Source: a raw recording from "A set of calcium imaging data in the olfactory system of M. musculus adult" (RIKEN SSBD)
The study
In vivo two-photon calcium imaging of the adult mouse olfactory system, comparing activity during nasal airflow and during odors at several dilutions.

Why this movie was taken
It is one trial of a concentration series with ethyl hexanoate, amyl acetate and blank trials. Here the odor is ethyl hexanoate 1:2700 (name and dilution inferred from the file label). The mouse is tracheotomized, with artificial sniffing at one cycle per 0.6 s (inferred). GCaMP3 reports calcium in olfactory bulb mitral/tufted cells, probably dendrites in glomeruli (inferred). Both panels show the same 509 x 24 µm strip, 0.66 µm per pixel. Top, gray: fluorescence, fixed contrast, lightly smoothed. Bottom: dF/F against the mean of 48-53 s, 4 µm blur: black no change, red +30%, yellow +80%, white +150% or more, blue -25%, cyan -50%. The 207 frames, 0.106 s apart and each the mean of 3 scans, cover 48.0-69.8 s of a 73 s recording. Odor onset is not recorded; about 55 s is inferred from signal timing in sampled trials of the series, so it is not an independent time mark. Odor end is unknown. Motion and bleaching are uncorrected; detector offset is not subtracted.

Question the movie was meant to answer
Does calcium signal in the strip change around the inferred odor time, and if so where, when, in which direction, and with any relation to the sniff cycle?

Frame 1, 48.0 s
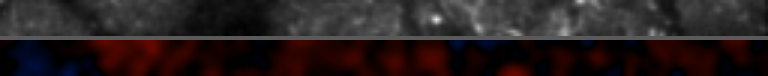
The strip most likely crosses a row of olfactory bulb glomeruli, where axons of sensory neurons sharing one odorant receptor release glutamate onto mitral and tufted cell dendrites. Depolarization lets calcium into those dendrites, and GCaMP3 brightens as it binds it. Periglomerular and short-axon interneurons can restrain both the axon terminals and the dendrites, so a glomerulus may be excited, suppressed or left unchanged. Airflow alone can also drive sensory neurons, partly through their mechanical sensitivity, so artificial sniffing should provide a rhythmic background input. The experiment asks what dilute ethyl hexanoate adds to that background, and in which glomeruli.

Here the GCaMP3-bearing neuropil forms hazy patches roughly 50-90 µm wide, a plausible glomerular size, separated by dim gaps that may be vessels or unlabelled tissue. One stretch holds brighter strands and a compact bright spot, perhaps thick dendrites and a small cell body.

The tissue is in its pre-odor state, about 7 s before the inferred onset. Several patches sit modestly above their 48-53 s mean and one end lies slightly below it. These weak departures belong to the baseline itself; they could be sniff-driven or spontaneous activity, noise, slight motion or early bleaching, and one frame cannot separate these.

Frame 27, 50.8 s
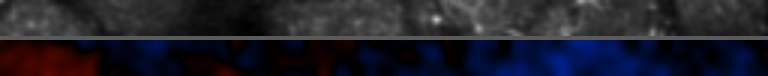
The glomeruli are still idling before odor, and the airflow is already driving some of them rhythmically. The patch with short bright strands, which I call the neighbour because it borders the stretch with the long branching strand, rises to about 5-10% above its mean and falls to about 5-10% below it every 0.6 s, the artificial sniff interval, with highs at 48.6, 49.3 and 49.8 s and lows between them. It ends this interval low, at 50.8 s, when the patch at the opposite end is raised by about 7%. That raised area stops near the dim gap bordering the patch, as expected if dendrites in one glomerulus share input from their own sensory axons and fluctuate together.

The end patch swings less, about 3% either way, and runs nearly opposite to the neighbour, so a uniform change in brightness cannot be the cause. Sensory axons recruited by airflow at different moments of the sniff would produce this; sensory neurons are known to respond to airflow pressure itself (PMC8007577). The other patches, including the one around the long branching strand, waver by only 2-3%. No patch holds a sustained rise or fall. These swings set the background an odor response must exceed, and their dips should not be read as inhibition.

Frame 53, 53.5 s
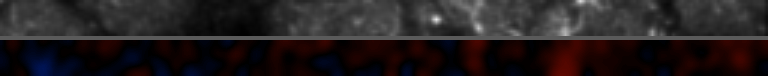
The glomeruli are still in their pre-odor state, and the airflow keeps driving them once per sniff. The neighbour patch with short bright strands peaks at 51.1, 51.7, 52.2, 52.9 and 53.5 s, about 0.6 s apart, each time 5-10% above its mean, with lows of similar depth between. The patch at the opposite end peaks near 51.4, 51.9, 52.5 and 53.2 s, so the two alternate by almost exactly half a sniff cycle.

The regular half-cycle offset fits glomeruli whose sensory axons are recruited at different phases of the airflow, though interglomerular inhibition could contribute to it. The strands brighten and dim in place, with sideways drift of less than about 0.5 µm, so lateral motion is not the cause; movement in depth linked to airflow is harder to exclude, but it would have to lift one patch while lowering another. The same rhythm and the same opposition appear in a no-odor trial of this strip, so neither needs odor. No patch holds a rise or fall, so no odor response has appeared.

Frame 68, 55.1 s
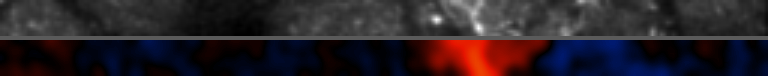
A single glomerulus-sized territory has just been strongly excited, the first calcium change to clearly exceed the background. It is still at baseline at 55.0 s; within about 0.1 s GCaMP3 fluorescence climbs about 30-40% along the branching strand and 15-20% in the neuropil around it, across roughly 90 µm. This fits sensory axons recruited by ethyl hexanoate releasing glutamate onto mitral/tufted dendrites, opening their calcium channels and NMDA receptors. The strand brightens in place and distant patches barely change, making motion a weak explanation. Within this trial the timing alone cannot confirm odor, since 55 s was itself inferred from such signals. But the same glomerulus rises within 0.1 s of this moment with ethyl hexanoate at 1:300 and 1:8100 and does not rise in a no-odor trial, which makes odor the likely cause.

The neighbouring patch is about 6% below its mean, but it dipped by 6-8% at 53.7-53.8, 54.3-54.4 and 55.0 s as part of its 0.6 s sniff rhythm, so this is an ordinary trough and lateral inhibition is not shown.

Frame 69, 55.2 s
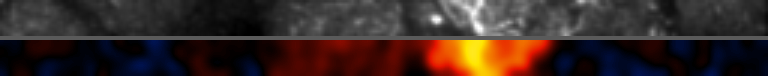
Calcium is still pouring into the excited glomerulus faster than its dendrites can clear it. In about 0.1 s the response roughly doubles, to about 75-90% above baseline along the branching strand and 40-60% in the surrounding neuropil. The active territory grows stronger but hardly wider, and its edge still follows the dim gap beside the next patch. That fits mitral/tufted tufts sharing one set of sensory axons, with glutamate and further depolarization probably sustaining calcium entry. GCaMP3 lags the spiking, so the drive began somewhat earlier than the signal shows. The strand's larger change may reflect stronger calcium entry or less dilution by unresponsive background.

The neighbour that was dim at 55.1 s returns close to baseline just as this glomerulus surges, which further weakens lateral inhibition as the cause of its dip. The patch on the other side rises by about 10% as a whole, more than its usual 2-3% sniff swing, so it may be starting a response of its own. The surge far exceeds earlier swings, favouring odor, but it still lies within one sniff.

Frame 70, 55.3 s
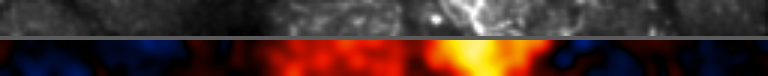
A second glomerulus has now joined the first, so at least two sets of mitral/tufted dendrites are being excited within the same sniff-length window. Across the roughly 90 µm patch on the other side of the dim gap, GCaMP3 climbs in about 0.1 s from about 10% to 25-30% above baseline, continuing the rise that began at 55.2 s.

The whole patch brightens together while the gap stays closer to baseline, which argues against glutamate or calcium spreading from the first glomerulus and favours its own sensory axons being recruited. Its rise trails the first glomerulus by about 0.1 s. With ethyl hexanoate at 1:300, where this patch responds as strongly as the first one, it still trails by about 0.1 s. A weak signal crossing the noise late therefore does not explain the delay; input arriving at a later sniff phase, or slower sensory neurons, fits better. Its smaller size here, and its still smaller response at 1:8100, suggest its receptor binds this odor less tightly.

The first glomerulus is still gaining, to about 95-110% along the strand, but more slowly, so calcium entry and clearance may be nearing balance. Distant patches stay slightly below baseline, within their earlier swings, so the excitation remains selective and inhibition is not shown.

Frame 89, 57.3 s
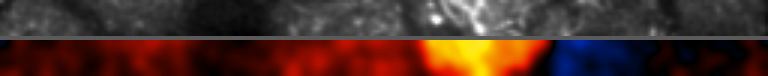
The excitation outlasts a single sniff, which makes an odor response much more likely, and a no-odor trial of this strip shows nothing like it. In the first glomerulus, mitral/tufted dendrites hold calcium about 75-120% above baseline along the strand for 2 s, over three sniff lengths, without the active territory widening. Calcium peaks at 55.8, 56.5 and 57.0 s, one sniff apart, with troughs of 75-80% between. That fits sniff-timed input whose pulses GCaMP3 blurs together, because calcium is not cleared between them.

The second glomerulus behaves differently. Its sniff peaks shrink one after another, from about 57% at 55.9 s to 45% at 56.5 s and 31% at 57.1 s, while the first glomerulus barely weakens. The decline is therefore in the pulses themselves and not a matter of sniff phase. Sensory adaptation, vesicle depletion or presynaptic inhibition could each weaken its drive; in other mice, such fading across inhalations is often already present in the glutamate reaching the dendrites (PMC8059884).

The neighbouring patch dips when the first glomerulus ebbs and recovers near its highs, as its airflow rhythm did before odor, so lateral inhibition is not shown. The distant patch beyond the second glomerulus has begun a slow climb, averaging about 10% over the last sniff, against 2-3% swings before odor; the no-odor trial lacks it.

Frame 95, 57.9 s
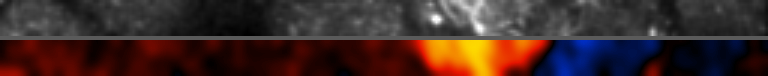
The excited glomerulus is driven in pulses: its mitral/tufted dendrites load and partly clear calcium within about one 0.6 s sniff. GCaMP3 dips slightly at 57.4 s, peaks at 57.6 s at about 110-120% above baseline along the strand, and falls to 65-75% by 57.9 s. Odor-driven glutamate release probably strengthens with each airflow pulse and weakens between them, while leftover calcium and GCaMP3's slow release keep the signal well above baseline. The last level is below the 57.4 s trough, but one low point could be a deeper trough rather than a fading response.

The second glomerulus shows only a weaker pulse, about 17% at its peak and 6% at the end, so its early strong phase has not returned. The dim neighbour returns to baseline as the first glomerulus peaks, then dips to about 10% below it again; this opposes rapid reciprocal inhibition, though slower suppression remains possible. Small spots at that neighbour's far edge brighten and dim separately, but the tissue has shifted sideways by less than about 0.5 µm, so lateral movement does not drive these pulses.

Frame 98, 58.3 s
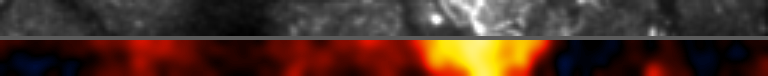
The excited glomerulus is receiving another pulse of drive, so the low level at 57.9 s was a trough between pulses, not a fading response. GCaMP3 in its mitral/tufted dendrites climbs first along the branching strand at 58.1 s, then across the surrounding neuropil at 58.2 s, reaching about 100-115% along the strand by 58.3 s. That nearly matches the 57.6 s peak roughly one sniff later, as expected if each airflow pulse renews odor-driven glutamate release onto calcium not yet cleared. The strand is slightly ahead even as a fraction of its own rise, so its stronger signal may not be the whole reason for the lead.

The dim neighbour is lowest at 58.0-58.1 s, about 10% below baseline, and recovers fully as the first glomerulus surges. Shared airflow input could lift both, and this trough is only slightly deeper than its pre-odor ones. The second glomerulus gains from about 3% to 14%, two to three times its pre-odor sniff swing, so a small odor-driven pulse probably remains. The distant patch rises to about 15%, on top of a level that has been climbing since about 56.5 s, so it too is probably responding to the odor.

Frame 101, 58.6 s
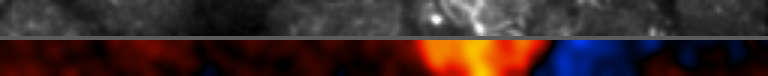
The excited glomerulus is between pulses again, with its mitral/tufted dendrites clearing calcium faster than fresh input restores it. GCaMP3 stays near its peak at 58.4 s, then falls to about 65-70% above baseline along the strand and 40-50% in much of the neuropil by 58.6 s. This partial decline is slow enough to fit calcium extrusion plus GCaMP3's own decay after glutamate release weakens, so it needs no active inhibition.

The neighbour dims at the same time, to about 13% below baseline on the side next to the excited glomerulus and about 7% on its far side. Coming one sniff after the 58.0 s low, this again fits its sniff-linked trough. The stronger near-side dip is not in itself a sign of lateral inhibition, because that side already swung more than the far side before odor; its trough is only a few percent deeper now.

The patch at the opposite end rises weakly to about 7% as these two fall, as it did before odor. Background airflow input at a different phase therefore probably persists beneath the odor response. The second glomerulus sinks back to about 4%, completing another small pulse.

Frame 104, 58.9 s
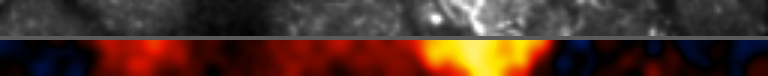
The excited glomerulus is taking in another pulse of input, one more calcium peak at the sniff interval after those at 57.6 and 58.3 s. GCaMP3 rises along the branching strand first, at 58.7 s, then through the neuropil, reaching about 100-110% above baseline on the strand by 58.9 s. This repeats the earlier strand lead, again even when each is scaled to its own rise, making chance noise less likely.

The dim neighbour recovers from about 13% below baseline to nearly zero during the same rise. Shared airflow drive explains this more simply than fast lateral inhibition, but delayed inhibition or movement in depth could still contribute; its highs now reach only baseline, whereas before odor they stood about 5% above it.

The distant patch beyond the second glomerulus climbs to about 20%, and over 30% in its core, the highest yet in a slow, sniff-stepped build-up. This looks like a late odor response of its own, since it now far exceeds its background swing. The end patch beside it slips slightly below baseline in its usual opposite phase to the neighbour. The second glomerulus regains only about 15%, so its early strong response has not returned.

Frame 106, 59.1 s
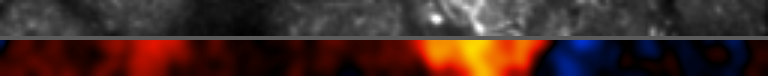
The excited glomerulus has passed another peak, and calcium in its mitral/tufted dendrites is draining before the next pulse. GCaMP3 falls over about 0.2 s from roughly 110% to 65-75% above baseline along the strand, and to 40-50% in much of the neuropil. This repeats the 58.6 s trough less than one sniff later, so the input still looks sniff-paced and calcium never fully clears.

The neighbour dims in step, to about 10% below baseline beside the excited glomerulus, while its far side changes little. That near side also swung more before odor, so the bias reflects its own airflow rhythm and does not by itself indicate inhibition. Light scattered from the excited glomerulus could also lift this edge at each peak, exaggerating the shared rhythm.

The end patch climbs from slightly below baseline to nearly 10%, again opposite in phase. The distant patch beside it holds about 17% overall and over 25% in its core, so its rise outlasts the sniff peak. The second glomerulus slips back to about 5%.

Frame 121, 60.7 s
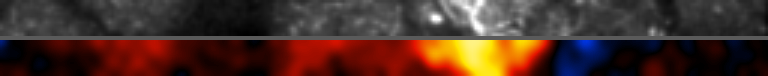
The excited glomerulus keeps following sniff-paced drive nearly 6 s after the inferred onset, but its response is slowly fading. Calcium in its mitral/tufted dendrites peaks at 59.4, 60.1 and 60.7 s, one sniff apart, with troughs at 59.8 and 60.4 s. Averaged over the strand these peaks reach about 90-100%, against about 118% at 56.5 s, and the troughs sink in parallel. Its sensory axons therefore still release glutamate on every sniff, with mild adaptation or presynaptic inhibition trimming it.

The second glomerulus rises and falls with nearly the same timing, from about 2% in the troughs to 10% and finally 16% at 60.7 s. It still receives timed input, larger than its pre-odor swing, so a depressed odor drive probably persists. The end patch runs opposite. The distant patch beside it pulses between about 11% and 22%, a sustained response rather than a passing swing.

The neighbour's near side comes back only to baseline at the 59.5 and 60.1 s peaks and stays about 5-7% below it at 60.7 s, whereas its highs exceeded baseline before odor. This favours mild slow suppression. The same patch did not dim at this time in a no-odor trial, so bleaching alone is unlikely, but movement in depth or a changing background remains possible.

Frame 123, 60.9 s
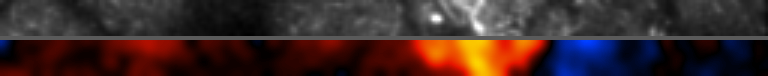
The excited glomerulus is between pulses again, with its mitral/tufted dendrites clearing calcium after the 60.7 s peak. GCaMP3 falls steadily over about 0.2 s, from near 95-115% to about 65-70% above baseline along the strand and to 35-50% in much of the neuropil. Weaker glutamate release plus ordinary calcium removal could produce this without active inhibition.

The second glomerulus drops in two even steps from about 16% to 6%. It has fallen this way after its small peak on each recent sniff, so a fading sniff pulse explains the drop without invoking movement.

The neighbour darkens from its near side across much of the patch, to about 12% below baseline there and about 8% on its far side, with a few points near 20%. Its pre-odor troughs reached 8-10%, so a sniff-linked dip seems to add to the slightly lower level it kept at the last peak, which slow or lingering lateral inhibition could explain. The distant patch eases only from about 15% to 11% and the end patch rises slightly, so a uniform brightness loss is not the cause.

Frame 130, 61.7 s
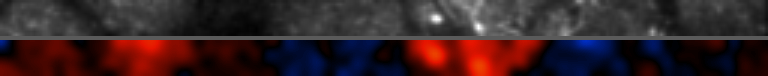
The drive to the excited glomerulus is weakening, though it still arrives at about the sniff interval. After a trough at 61.0 s, calcium in its mitral/tufted dendrites peaks at 61.2-61.3 s, about 0.6 s after the last peak, but at only 75-85% above baseline along the strand. It then falls to about 30-40% by 61.7 s, well below earlier troughs. Sensory axons probably release less glutamate per pulse, because odor is leaving or because adaptation or presynaptic inhibition has caught up; another cycle is needed to confirm the decline.

The second glomerulus shows no clear pulse and sinks about 4% below baseline, whereas the distant patch holds about 17%, and more in its core, so brightness is not falling everywhere.

Much of the neighbour returns near baseline at 61.3 s, and its next dip, about 10%, is shallower than the last. This small recovery weakens bleaching or steady drift as causes of its lower level at 60.7 s. Easing lateral inhibition would fit, but so would changing sniff input or movement in depth.

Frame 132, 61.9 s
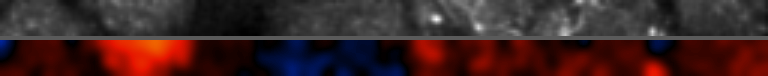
The excited glomerulus has lost most of its drive: its next peak is due about now, yet calcium in its mitral/tufted dendrites keeps falling. GCaMP3 along the strand drops from about 30-40% to 12-17% above baseline in 0.2 s, confirming the decline suspected at 61.7 s. The fall is no faster than those between earlier pulses, so calcium clearance and GCaMP3 release without fresh glutamate explain it, and the tissue shows no sideways jump. Odor leaving is the likely cause, since this glomerulus also collapses at about this time with 1:8100 ethyl hexanoate.

Several other territories rise together on this same sniff. The neighbour climbs from about 5% below to 8% above baseline, its first high at pre-odor level since odor arrived. The patch beyond it gains about 10%, and the distant patch reaches 28% overall and about 45% in its core, its strongest level yet. The second glomerulus stays slightly below baseline. The 1:8100 trial shows the same three rises at 61.8 s and the no-odor trial shows none, so they probably mark odor offset. Release from inhibition while airflow still drives these glomeruli would fit, as would offset responses of their own inputs.

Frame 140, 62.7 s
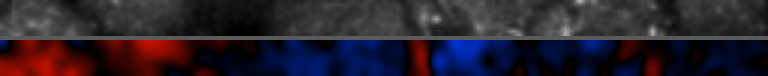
The odor-excited glomerulus has lost its pulsed drive, and background sniff rhythm is again the main activity elsewhere. Its mitral/tufted dendrites show no peak one sniff after the missed one, and GCaMP3 along the branching strand slides smoothly to about 11% below baseline by 62.7 s, near 20% in its core. Odor leaving explains the lost pulses, and after-suppression could explain the undershoot. The compact bright spot dims with the glomerulus but stays in place. A second small structure about 10 µm away, in the dim gap, becomes brighter beside it. With 1:300 ethyl hexanoate this structure lights up strongly in the same position, so it is probably a separate cell or process with its own slow calcium rise, not a sign of displaced tissue.

The neighbour is low at 62.2 s, raised about 10% at 62.5 s and low again at 62.7 s. Its 61.9 s rise was therefore a sniff peak, but these peaks stand at the pre-odor height after reaching only baseline late in the odor. The end patch runs opposite, reaching about 15% at 62.2 and 62.7-62.8 s.

The distant patch pulses again to 22% at 62.5 s and falls to 10% by 62.7 s. The second glomerulus stays 6-7% below baseline, without a clear pulse; it dips similarly in the 1:8100 trial but not without odor, so suppression is more likely than bleaching.

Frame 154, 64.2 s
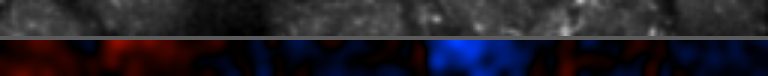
The odor-excited glomerulus stays quiet and below its baseline, while background sniff drive continues around it. GCaMP3 along the branching strand holds about 15% below baseline, 20-25% in its core, for 1.5 s without a clear pulse, and the lower level reaches further across the patch. Lost odor drive followed by after-suppression would fit; in other mice, suppressed mitral/tufted calcium usually goes with reduced glutamate input (PMC8059884). The same deficit follows ethyl hexanoate at 1:8100 but is absent without odor, so bleaching or a chance depth shift is a poorer explanation. The small structure beside the compact spot loses its extra signal over the same 1.5 s, as a slow calcium transient would.

The end patch peaks at 62.8, 63.4 and 64.0 s at about 10-15%, and the neighbour peaks between them at 63.1 and 63.7 s, about 5% up. This is the pre-odor alternation at the 0.6 s sniff interval, so airflow input continues.

The distant patch still pulses, but its peaks shrink from 17% at 63.0 s to 11% at 63.7 s, so its late drive is fading over several sniffs. The second glomerulus recovers from about 7% below to near baseline.

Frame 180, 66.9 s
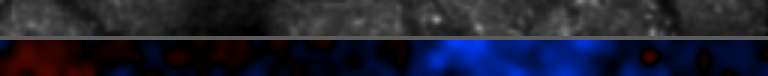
The formerly excited glomerulus receives no renewed odor drive, while its surroundings settle into their pre-odor sniff rhythm. GCaMP3 along its mitral/tufted dendrites stays about 15-18% below baseline throughout, near 25% in its core, whether the neighbour is high or low, so this is a lasting lower level rather than a sniff trough. Lingering after-suppression would fit. A depth shift cannot be excluded in one recording, but sideways drift is negligible and the deficit follows this odor in other trials. The small structure in the dim gap has returned close to baseline by about 65 s.

The neighbour swings every 0.6 s, from lows of about 10% below baseline on its near side, as at 65.2, 65.8 and 66.3-66.4 s, to highs near baseline at 65.5 and 66.5-66.6 s. The end patch runs opposite, from about zero to 10%, as before odor. The neighbour's highs no longer rise above baseline, having stood at 7-10% soon after odor. The no-odor trial also drifts down by a few percent this late, so this slow loss need not be inhibition.

The distant patch's late response dies away by about 65.5 s, roughly 3.5 s after its peak. The second glomerulus stays within 5% of baseline, which argues against strong uniform bleaching.

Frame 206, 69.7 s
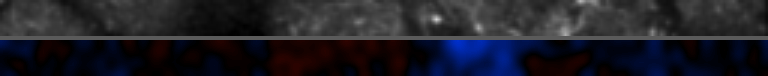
The glomeruli are back to sniff-paced background activity, except that the formerly excited one stays low until nearly the end of the movie. GCaMP3 along its mitral/tufted dendrites remains about 15-18% below baseline, over 20% in its core, easing to about 11% by 69.7 s. It still swings by only 1-2% with the sniff, about as little as before odor, so faint airflow input may reach it. A deficit lasting about 7 s, which starts as the odor drive ends and only now begins to ease, fits prolonged after-suppression of ongoing activity. Ethyl hexanoate at 1:8100 leaves it too, and the no-odor trial does not. A depth shift would have to recur in step with the odor, which makes it less likely.

The neighbour peaks near baseline at 67.9, 68.4, 69.1 and 69.6-69.7 s, while the end patch peaks between them at only 5-8%. The alternation of about half a sniff cycle is therefore the same as before odor. The second glomerulus swings within about 4% of baseline, so odor drive has not been renewed.

Overall, excitation was selective and sniff-paced; weaker suppression follows it, but its mechanism remains unproven.

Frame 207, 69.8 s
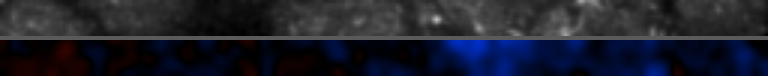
The glomeruli end the movie in background activity, with no renewed odor drive. In this last 0.1 s the neighbour's near side slips from baseline to about 5% below it, while the end patch rises by about 3%. That is the same opposition seen before odor, here between adjacent frames, and it matches the point in the 0.6 s rhythm at which the neighbour leaves its high. It fits airflow input reaching the two at different sniff phases. The second glomerulus falls from about 3% above to just below baseline in the same step, within its usual sniff swing. One step of this size adds little on its own.

The formerly excited glomerulus stays about 12% below baseline along its strand, near 18% in its core, while its surroundings change, so its deficit still looks largely independent of sniff phase. After-suppression remains the likelier reading and a lasting depth shift is still possible. The movie stops with recovery at best just starting.

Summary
In olfactory bulb glomeruli, sensory axons sharing one odorant receptor excite mitral/tufted dendrites. Calcium enters those dendrites, and GCaMP3 reports it. From 48 to 55.0 s, airflow alone drove weak calcium swings every 0.6 s, strongest (about 7%) in the patch I call the neighbour and half a cycle later in the end patch. At 55.1 s calcium rose steeply in one glomerulus around a branching strand, reaching about 100% above baseline by 55.3 s. A second glomerulus followed about 0.1 s later, peaked at 57% at 55.9 s and lost height on each sniff, to about 17% by 57.6 s. The first pulsed at every sniff for about 6 s, fading by roughly a fifth, because glutamate release was probably renewed before calcium cleared. A distant patch built up slowly from about 56.5 s to 20%. The first glomerulus collapsed between 61.3 and 61.9 s; on that last sniff the distant patch peaked at 28%, then decayed over about 3.5 s, and the neighbour's sniff peaks returned to pre-odor height. The first glomerulus then stayed about 15% below baseline, easing slightly at the end.

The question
Yes, calcium changes near the inferred odor time. The bright-stranded glomerulus rises from 55.1 to 61.9 s, the second more briefly, and the distant patch late, as frames at 55.3, 57.3 and 61.9 s show. Onset was inferred from such signals, but a no-odor trial of the same strip lacks all three rises, and ethyl hexanoate at 1:300 and 1:8100 starts the first within 0.1 s of the same time, so odor is the likely cause. All patches follow a 0.60 s rhythm before, during and after odor; airflow was not recorded, so only relative phase is known. Decreases are small: the neighbour's sniff peaks drop by about 5% late in the odor, the second glomerulus dips 6-7% just after it, and the first undershoots by about 15%. The last two recur at 1:8100 and not without odor, so they are odor-linked, but reduced input and inhibition are not separated.

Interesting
1. The second glomerulus faded within about 2 s while the first stayed strong. The first responds about equally at 1:300, 1:2700 and 1:8100, so it is probably near saturation, while the second scales with concentration. Its receptor input may adapt faster, or presynaptic inhibition may curb it more. I am sure of the difference, unsure of the cause. Imaging glutamate and dendritic calcium together, with and without GABA-B blockade, would help locate the decline.

2. The distant patch built up during odor and peaked at 61.9 s as the first glomerulus collapsed, with smaller rises in the neighbour and the patch beyond it. The 1:8100 trial repeats this, so an odor-offset event is likely, though release from inhibition and offset input both fit. The neighbour also drifts by 5-15% without odor, so its part is less certain. Recorded odor valve and airflow, and varied odor duration, would test it.

3. The first glomerulus stayed below baseline for about 7 s. Repetition across ethyl hexanoate trials favours after-suppression or lost ongoing input over a depth shift, and sideways drift was under 0.5 µm. A calcium-insensitive structural label and a longer recovery would settle it. A small structure in the dim gap brightens late, much more strongly at 1:300, and may be a separate cell with an offset response, which juxtaglomerular neurons are known to have (PMC3578271).

